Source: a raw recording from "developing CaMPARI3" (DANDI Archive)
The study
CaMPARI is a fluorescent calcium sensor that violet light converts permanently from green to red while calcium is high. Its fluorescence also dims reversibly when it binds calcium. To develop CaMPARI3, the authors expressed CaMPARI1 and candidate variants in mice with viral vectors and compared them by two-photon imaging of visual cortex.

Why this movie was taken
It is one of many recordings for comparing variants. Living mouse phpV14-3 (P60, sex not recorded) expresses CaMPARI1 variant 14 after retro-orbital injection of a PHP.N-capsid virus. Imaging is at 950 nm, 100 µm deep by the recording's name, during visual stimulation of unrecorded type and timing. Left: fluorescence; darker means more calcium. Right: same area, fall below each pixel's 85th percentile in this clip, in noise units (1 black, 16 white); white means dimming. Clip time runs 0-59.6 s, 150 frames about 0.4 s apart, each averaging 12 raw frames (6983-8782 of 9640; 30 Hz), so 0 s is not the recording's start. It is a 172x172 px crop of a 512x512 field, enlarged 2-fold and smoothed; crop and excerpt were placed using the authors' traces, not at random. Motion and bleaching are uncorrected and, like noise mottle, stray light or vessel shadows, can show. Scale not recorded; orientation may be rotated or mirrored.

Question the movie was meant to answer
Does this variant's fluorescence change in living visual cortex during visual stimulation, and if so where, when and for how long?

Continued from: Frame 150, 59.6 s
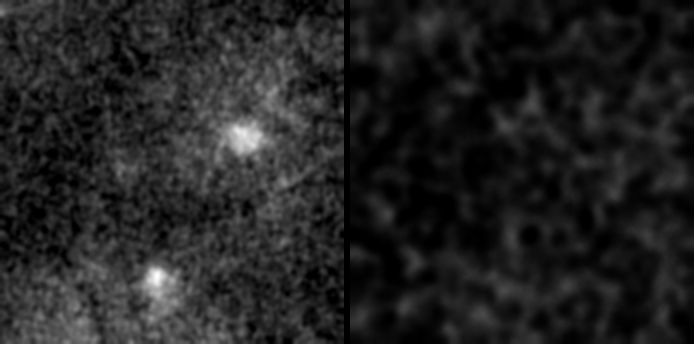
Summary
In mouse visual cortex, spiking admits calcium into neurons. Calcium binding dims CaMPARI1 variant 14, and clearance lets it brighten again. Two bright structures, probably cell bodies, lie in weakly labelled neuropil.

The tissue dimmed broadly around 4-8 s, 9.5-13.5 s and briefly near 16.4 s. Neurites or a faint body beside the lower structure came and went in the longer episodes, so depth shifts probably contributed. A larger broad dimming began near 19 s and reached both structures. The upper structure darkened about twice as much as the tissue near it, bottomed out at 21-22 s, was the only place clearly dimmed by 23.6 s, and recovered by about 28 s. It then stayed bright apart from faint tissue-wide changes, as expected of a cell at low calcium.

The lower structure dimmed weakly on its own at about 39-41 s, and again from 46.8 s, peaking at 48.0 s with a remnant to about 50.8 s, while its outline changed. Later tissue-wide changes, including the one unresolved at 59.6 s, were faint and again accompanied by shifting anatomy.

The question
The movie answers this partly. Fluorescence does fall and recover, most convincingly in the upper structure: onset is near 19 s, dimming is still strong at 22.8 s, and recovery is complete by about 28 s, roughly 9 s in all. The lower structure's two small dips, near 40 s and 48 s, could be weak calcium events or movement, and much of the broad neuropil dimming could be movement.

The upper event fits reversible calcium binding because it is local, reversible and outlasts the surrounding dimming by 3-4 s, although a local depth shift is not excluded. It occurred once and stimulus times are unknown, so the movie cannot show that it was visually evoked. The excerpt was also chosen using the traces, so it cannot show how common such responses are.

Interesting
1. The upper structure took about 6 s to recover, with a time constant near 3 s. Purified CaMPARI1 releases calcium with a time constant of about 3.4 s (PMC6202339), so slow unbinding could explain the tail if this variant is similar; tapering firing could too. I am fairly confident of the slow decay but not of its cause. Recording spikes electrically while imaging, plus measuring the purified variant's unbinding rate, would separate them.

2. The upper structure's response grew out of a tissue-wide dimming. Arousal or locomotion might have moved the brain and also driven the cell, but earlier, weaker broad dimmings brought no such response, so coincidence is possible. My confidence is low. Tracking running, pupil and brain position, with a calcium-insensitive second fluorophore, would test it.

3. From about 20 to 23 s a patch dims beside the lower structure, where the faint body seen at 0 s lies. It could be a second cell active with the upper one, but that body also fades in other broad dimmings, so focus drift is at least as likely. My confidence is low. Fast volumetric imaging over repeated trials would show whether they respond together.

